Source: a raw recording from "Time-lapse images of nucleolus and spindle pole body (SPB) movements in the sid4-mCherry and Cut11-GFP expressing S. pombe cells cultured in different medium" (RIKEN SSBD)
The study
Live fission yeast grown in five media (YEA with 3% glucose, taken as the reference; YEA with 0.04% glucose; YEA with 3% glucose and NH4Cl; EMM; EMMG) were filmed to study how nutrients affect movements in the nucleus. Each medium was imaged on a single day.

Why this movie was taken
It is one of several fields of cells in EMMG minimal medium (glutamate as nitrogen source). Green is Cut11-GFP, nuclear envelope. Magenta, taken about 5 s later, is a red marker of uncertain identity: listed as Sid4-mCherry (SPB), but the dataset is named "nucleolus" and the body is about 1 µm wide, so it is probably nucleolar. Overlap is white. Spinning-disk confocal, 60 frames 30 s apart, 0.0 to 29.5 min, 0.16 µm per pixel. Each frame is a maximum projection of 41 planes 0.2 µm apart, lightly smoothed, so depth is lost and envelopes can look like mottled discs. Contrast is fixed; bleaching and drift are not corrected. Eleven black frames are missing files. No stimulus is recorded; temperature and time in medium are unknown.

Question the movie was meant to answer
How, if at all, do the nuclear envelope and the red-marked body move or change over 30 min in this medium?

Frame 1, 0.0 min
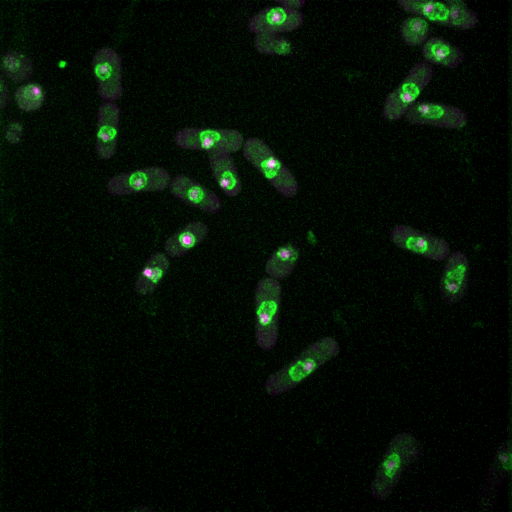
These are fission yeast cells growing in glutamate minimal medium, each with one nucleus bounded by an envelope that persists through the species' closed mitosis. Cut11 is a transmembrane nucleoporin, so Cut11-GFP reports pore-studded envelope; in other work it is also recruited to the spindle pole body (SPB) from prophase to mid-anaphase [PMC5981266]. In interphase, growing microtubule bundles push the nucleus, keeping it central while making SPB and envelope jiggle [PMC8015250]. The nucleolus, where rDNA is transcribed and ribosomes are assembled, normally lies away from the SPB [PMC6829894], and its activity follows nutrient supply. The movie asks how envelope and red-marked body move over 30 min of steady growth.

Nearly all cells appear to be in interphase: most nuclei sit near mid-cell, each with typically one red body, and no nucleus is stretched or split as in anaphase. Two nuclei lie off centre, toward the free end of the upper end-to-end cell and toward the outer end of the short cell in the central group. The body is broad and usually sits to one side of the nucleus, in some cells at the envelope's edge, which fits a nucleolus better than a compact SPB. Pore density is reduced over the nucleolus [PMC8967992], so a body that looks outside the Cut11 outline may still be enclosed by envelope. Where it looks central, it may simply lie above or below the nuclear middle in projection. Envelopes range from round to elongated or lobed, and two adjacent short cells, possibly recent sisters, carry especially bright red bodies, so the population is not uniform.

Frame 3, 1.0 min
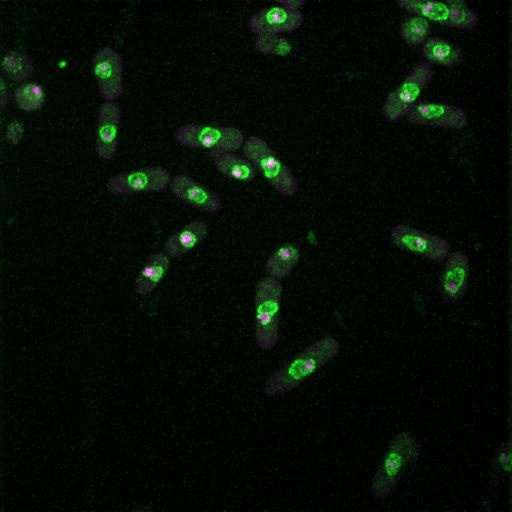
The nuclei keep changing shape within tens of seconds while staying near the same place in the cell, as expected if interphase microtubules push on a soft envelope; no microtubules are labelled, so that cause is inferred. The upper nucleus of the central group is triangular at 0.5 min and rounder by 1.0 min. In the cell just above the two bright-bodied cells, the nucleus draws out toward the free tip, and in the left cell of the right-hand pair it stretches away from its neighbour. In the lower of the two end-to-end cells, the lobe holding the red body becomes more sharply set off from the main envelope ring, so the nucleus deforms around a body that barely moves.

The largest movement is of a whole cell: a short cell swings about its inner end, after 0.5 min, toward its neighbour, carrying its nucleus about 2.4 µm within 30 s. It probably came loose or recently separated from a sister, though no septum is visible. Its red body now lies on the mid-cell side of the nucleus, suggesting that the nucleus did not simply turn with the cell. No nucleus enters anaphase.

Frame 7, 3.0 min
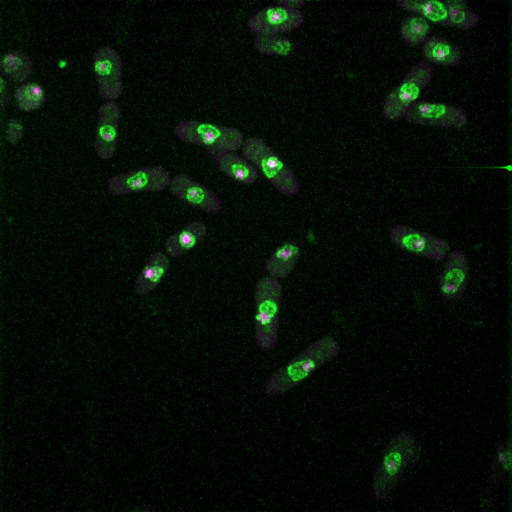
Interphase nuclei keep being pushed out of shape and relaxing, some around bodies that stay put and some with bodies that shift inside them. In the upper cell of the central group, the envelope widens by 2.5 min into a heart shape that tapers to the red body and still has that shape at 3.0 min, so this deformation outlasts a brief flicker. In its neighbour to the right, several lobes at 2.5 min merge into a smoother wedge 30 s later. The nucleus previously drawn toward one cell tip has become rounder, while the one in the cell to its left turns angular. These reversible changes, differing from cell to cell, fit local forces, probably from microtubules, acting on a pliable envelope rather than growth or mitosis.

In the short cell that swung, the envelope's centre hardly moves, but the body shifts about 0.5 µm, from the nuclear side facing mid-cell to the flank. The nucleus may have rolled in place after the swing and carried the body with it, or the body may have moved within the nucleus; projection cannot separate these. No nucleus enters anaphase.

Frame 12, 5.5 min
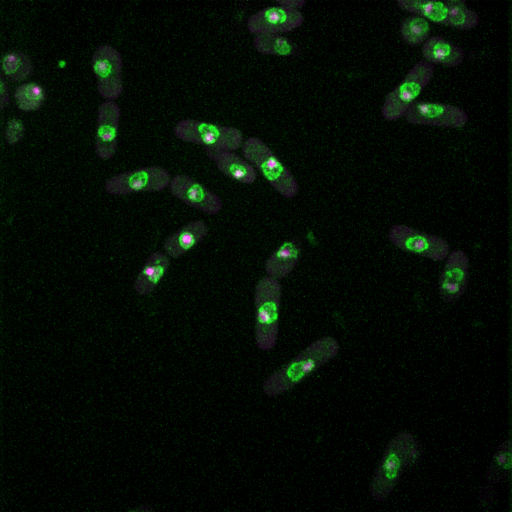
Interphase nuclei continue to shift and reshape, and in several cells the envelope moves more than the red body inside it. In the lower of the two end-to-end cells, the lobe holding the body is drawn back in by 3.5 min. By 4.5 min the envelope extends alongside the body, which now sits on the nuclear flank, and this arrangement persists at 5.5 min. A soft envelope that recoils once a local push or pull ends would behave this way.

In the left cell of the right-hand pair, the envelope moves about 0.5 µm toward the neighbouring cell until it encircles a body that shifts little more than 0.1 µm. It bears an end lobe on the neighbour's side at 4.5 min and is a smoother oval at 5.5 min. The nucleus may have slid past the body or rolled about the cell's long axis; projection cannot separate these.

The wedge-shaped nucleus in the central group becomes lobed, then rounder, with its body at one edge. The heart-shaped nucleus stays tapered around its body, so some shapes persist for minutes. The difference is not universal: in the lower bright-bodied cell the body moves more than the envelope's centre. No nucleus enters anaphase.

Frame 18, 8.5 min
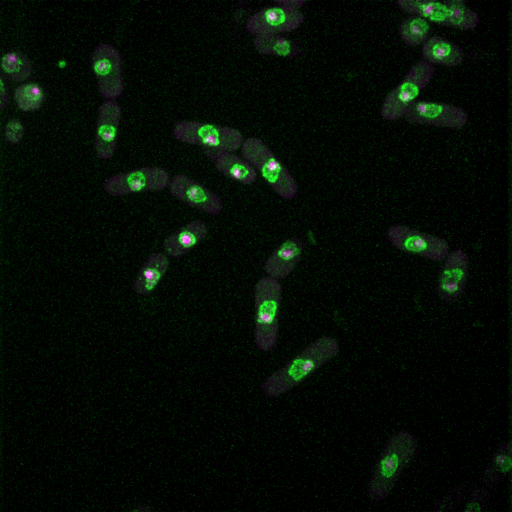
Nuclear envelopes are still being locally deformed and then relaxing, and even the longer-lived shapes prove reversible. In the upper cell of the central group, the heart-shaped nucleus pushes a lobe sideways at 6.5 min, is rounder by 7.5 min, and at 8.5 min narrows around its red body in a lower bulge. In the neighbour to the right, the body comes to occupy a small bulge at 7.0 min while the rest of the envelope tapers the opposite way by 8.5 min. A stiffer, probably nucleolar, mass beneath a pliable envelope could produce such bulges, though stiffness is not measured here.

In the long diagonal cell below, the envelope shifts toward an almost stationary body and surrounds more of it. In the short-cell pair with bright bodies, one nucleus lengthens along its cell while the other stays round, so the forces or the envelopes' compliance differ even between neighbours. No nucleus enters anaphase.

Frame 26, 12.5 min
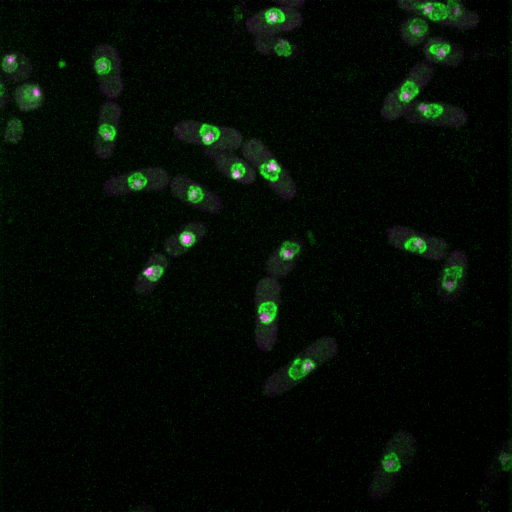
Interphase nuclei repeatedly relax toward rounder shapes, while several red bodies stand out in bulges at the nuclear edge. In the lower short cell with a bright body, the nucleus stretched along the cell at 8.5 min shortens by 10.0 min. Its body sits on the flank throughout and to 12.5 min, so the elongation was a transient deformation rather than early anaphase. The elongated nucleus in the isolated lower-right cell also becomes compact by about 11.0 min.

In the central group's right-hand cell, the envelope widens around 9.0–10.0 min, then narrows again around the body by 10.5 min. In the lower end-to-end cell the body comes to occupy a side bulge, and in the long diagonal cell the end lobe that has held the body since the start becomes more sharply set off. This recurrence suggests a nucleolus-like mass that resists the reshaping of the envelope around it, perhaps with microtubules pushing from outside. Tethering of the body to the envelope could give the same picture. The bodies are not fixed posts, however: in the upper central cell the body shifts about 0.5 µm while the envelope's centre ends within about 0.2 µm of where it began. No nucleus divides.

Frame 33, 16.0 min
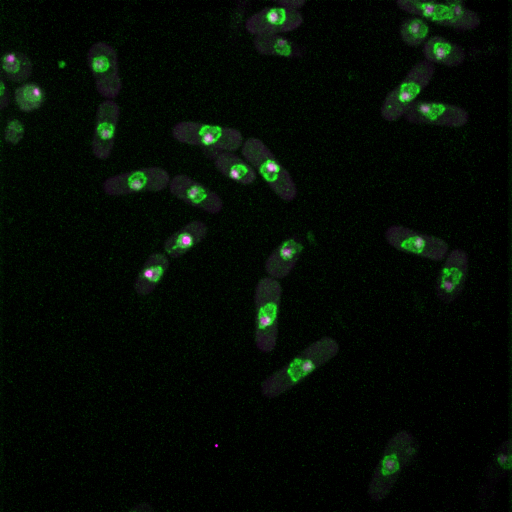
Envelope deformation now includes a narrow protrusion. In the upper of the two short cells with bright bodies, the nucleus is round at 14.0 min, becomes pointed toward the other short cell at 15.0 min, and by 15.5–16.0 min sends a thin Cut11-labelled tail that way, while its body stays in the rounded part. A faint Cut11 spot near that cell end predates the tail, which reaches toward it, so the tail may be membrane drawn out by a microtubule-linked attachment, or a remnant of an earlier division if these are sisters; neither is shown. With one rounded mass and one body, it does not look like anaphase.

The nucleus in the lower short cell tapers away from its body at 13.5–14.0 min and is more compact by 15.0 min. In the lower end-to-end cell, the envelope pushes a lobe past the body toward the free tip at 14.5 min, then draws it in and becomes an oval with the body at one end. In the left cell of the right-hand pair, the envelope extends toward the neighbour at 14.0 min and toward the free tip at 16.0 min, around a body that ends almost where it began. The upper central nucleus broadens opposite its body again, so this shape recurs. Such local, reversible changes still fit a pliable envelope around a less deformable, probably nucleolar mass.

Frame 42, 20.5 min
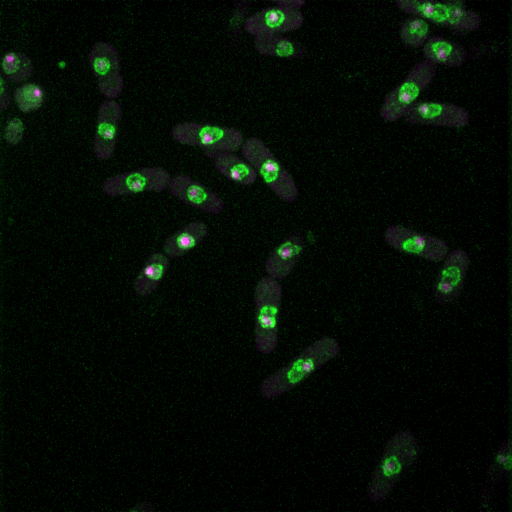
The long diagonal cell may be preparing to divide, while other nuclei keep putting out short-lived envelope extensions. In that cell, the longest isolated one at nearly 15 µm, a thin finger of envelope reaches toward one tip at 18.0 min and has mostly retracted by 18.5 min. A single compact Cut11 spot then stands out on the nucleus from about 19.0 min and is roughly twice as bright as the rest of the envelope by 20.5 min. Cut11 is recruited to the SPB from prophase [PMC5981266], so the spot may mark mitotic entry; a chance cluster of pores is still possible. The nucleus keeps one body and has not divided.

In the upper short cell with a bright body, the tail has pulled back by 17.0–17.5 min, leaving a bright spot just off the envelope. A second short extension and the spot reach toward the cell end at 18.0 min, the spot is back beside the nucleus by 19.0–19.5 min, and it is gone at 20.5 min. This to-and-fro fits a thin membrane link, or a detached patch, carried along a microtubule, although weak signal hides which.

The right-hand central nucleus necks beside its body at 17.5 min, then partly smooths. The lower end-to-end nucleus ends pinched at a waist, with its single body there. Without separated masses or paired Cut11 spots, this is not anaphase.

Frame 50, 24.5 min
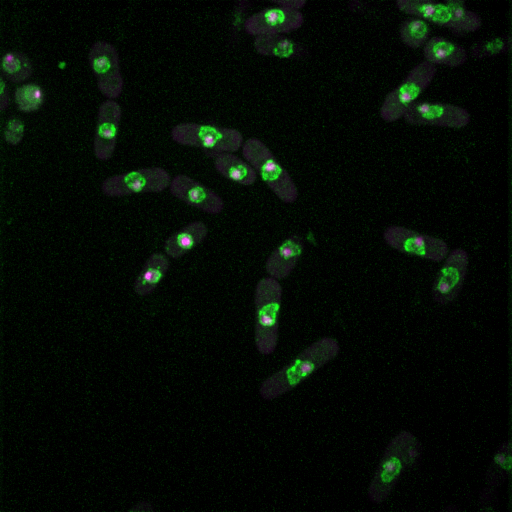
The long diagonal cell has entered mitosis. Its single Cut11 spot becomes two at about 21.5 min, and the pair moves apart across the nucleus, to about 1.2 µm at 22.0 min and 1.8 µm at 24.5 min. This is what two SPBs anchored in the envelope should do as a short intranuclear spindle forms, since Cut11 is recruited to them from prophase [PMC5981266]; tubulin is unlabelled, so the spindle is inferred. In another field in this medium, a cell with the same separating pair went on to anaphase within about ten minutes. A third Cut11-rich patch on a small envelope bump lies beside the pair, and the red body remains single and broad, apart from the spots, so it is not marking the SPBs.

Elsewhere interphase nuclei deform on two timescales. In the cell just above the bright-bodied pair, the nucleus points toward one cell tip at 22.5 min and has rounded up by 24.0 min, as expected of a short microtubule push or pull. The upper central nucleus extends a side lobe at 23.0 min, then draws most of it back. The lower end-to-end nucleus loses its waist by 23.0 min and becomes a wedge with the body at one end, so that pinch was reversible.

The lower bright-bodied cell again shows a small Cut11 spot beside its nucleus, like the one visible early in the movie, and a second blob against the envelope toward the outer tip at 24.5 min. The isolated lower-right nucleus lengthens again, without paired spots.

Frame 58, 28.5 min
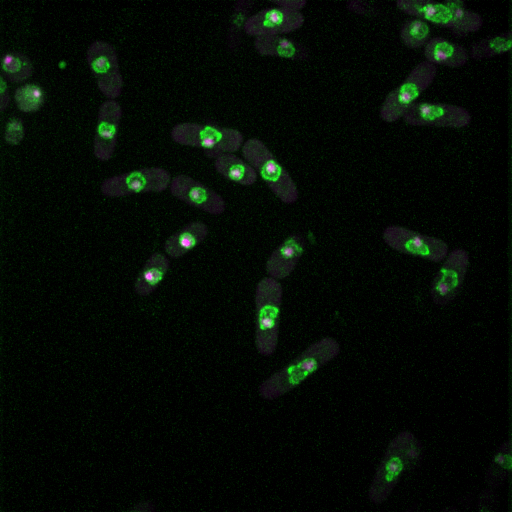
The long diagonal cell's mitosis advances while its neighbours remain in interphase. The two Cut11 spots, probably the SPBs, move from about 1.8 to 2.5 µm apart and flank a waist in the nucleus, which lengthens to more than twice its width at 28.0 min. Its body is still single and stays in one end lobe, so chromosome separation is not shown. An elongating spindle could reshape the nucleus from within here, in place of the cytoplasmic pushes inferred for the other cells.

In the left cell of the right-hand pair, the envelope tapers toward the outer tip at 25.0 min and is rounder by 26.5–27.0 min. By 28.0 min it extends toward the neighbouring cell, while the body stays nearly in place on its flank. Such a reversal fits forces, probably from microtubules, alternating between the two sides, although nuclear rolling could contribute.

The lower end-to-end nucleus stretches along the cell at 26.5 min, shortens by 27.0 min, and is indented beside its body at 28.5 min. The lower bright-bodied cell still shows faint Cut11 spots beside its nucleus at 28.5 min, which favours small persistent patches of pore-bearing membrane, although the larger blob seen at 24.5 min was transient. The isolated lower-right nucleus lengthens at 27.0 min, then shortens, with no paired spots and no anaphase.

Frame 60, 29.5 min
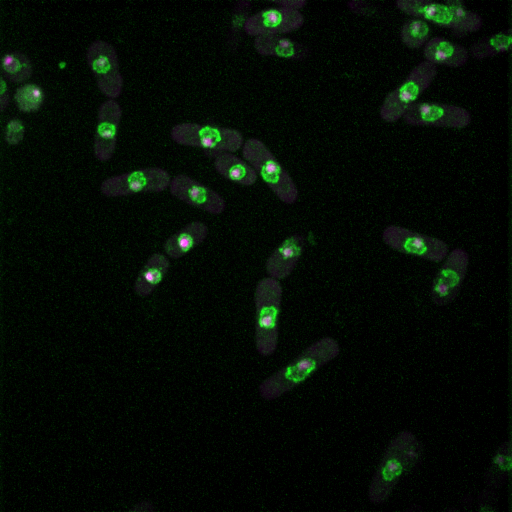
The long diagonal cell ends the movie in mitosis, apparently close to anaphase. Its two Cut11 spots reach opposite sides of the nucleus about 3 µm apart, now more nearly along the cell, the separation expected as a spindle lengthens. The nuclear waist smooths into one oval by 29.5 min, and the single body, now broader, moves about 0.75 µm from its end lobe toward the nuclear middle. In another cell in this medium, the body broadened and stretched in this way shortly before it divided in two. No split of body or nucleus is seen here before recording stops.

In the interphase cells, several envelopes relax within this last minute. The indented lower end-to-end nucleus becomes shorter and blockier, and the nucleus in the left cell of the right-hand pair draws back from its neighbour around a nearly stationary body. Relaxation is not synchronized: the right-hand central nucleus instead develops a slight waist beside its body.

Over 30 min, then, pliable interphase envelopes repeatedly reshape around a broad, probably nucleolar body, and one cell enters mitosis without reaching a visible nuclear division. Microtubule forces are the likely cause, but unlabelled. This field alone cannot show whether EMMG alters these movements; that needs the other media.

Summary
Most of these fission yeast nuclei are in interphase: a pliable, Cut11-marked envelope is repeatedly deformed while keeping its place in the cell and holding one broad, probably nucleolar body. In other work, microtubules push on the nucleus and deform its envelope [PMC8015250]; they are unlabelled here. One nucleus was triangular at 0.5 min and rounder by 1.0 min. Slower shapes lasted minutes, such as the central group's recurring heart shape (from 2.5 min). A thin Cut11 tail formed at 15.5–16.0 min and pulled back by 17.0 min, leaving a spot that moved out and back before it was lost by 20.5 min. The long diagonal cell entered mitosis: one Cut11 spot from about 19 min became two at 21.5 min, and these moved about 3 µm apart by 29.5 min, as expected of SPBs. No nucleus reached visible division. Separately, one short cell swung abruptly between 0.5 and 1.0 min, probably after loosening from a neighbour.

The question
Partly. Envelopes change shape reversibly, within 30 s to several minutes and without synchrony between cells (0.5–1.0, 6.5–8.5, 15.0–17.5 and 28.5–29.5 min). Body and envelope centres move about equally, with a median of 0.09 µm per 30 s each; bodies clearly move less only in some cells, such as the left cell of the right-hand pair. The conspicuous excursions are local changes of outline. Bodies also change position within the nucleus: about 0.5 µm in the short cell after its swing, and 0.75 µm in the last minute of the mitotic cell. Projection, 30 s sampling and the 5 s channel delay blur rolling, sliding and fast motion. The body stays separate from the mitotic Cut11 spots, which favours a nucleolus, but no medium effect can be judged from this field alone.

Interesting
1. Mitotic entry (long diagonal cell, 19–29.5 min). Cut11 is recruited to SPBs from prophase to mid-anaphase [PMC5981266], and a cell in another EMMG field shows the same separating pair before it divides. I am confident of mitosis, less so of its exact stage at the end. Tubulin and a verified SPB marker, with longer filming, would settle it.

2. Envelope tail and spots (15.0–20.5 min, bright-bodied pair; small spots from the start). A microtubule-linked site may draw out membrane, or pore-bearing patches may remain from an earlier division. Nucleophagy, which releases envelope protrusions in nitrogen-starved cells [PMC13201548], is a more remote possibility. The tail is clear; its cause is uncertain. Tubulin and Atg8 markers, faster z-stacks and brief microtubule depolymerization would test this.

3. Uneven growth (early versus late frames). Most measurable cells lengthen by about 5–8% in 25 min. The long diagonal and isolated lower-right cells grow mainly at one tip although neither end touches a neighbour, so one-ended growth does not require contact. The two short bright-bodied cells stay at about 8.2 µm. I am moderately sure; tilt could contribute. Lectin pulse-labelling and lineage tracking would show whether these two have just divided or stopped growing.

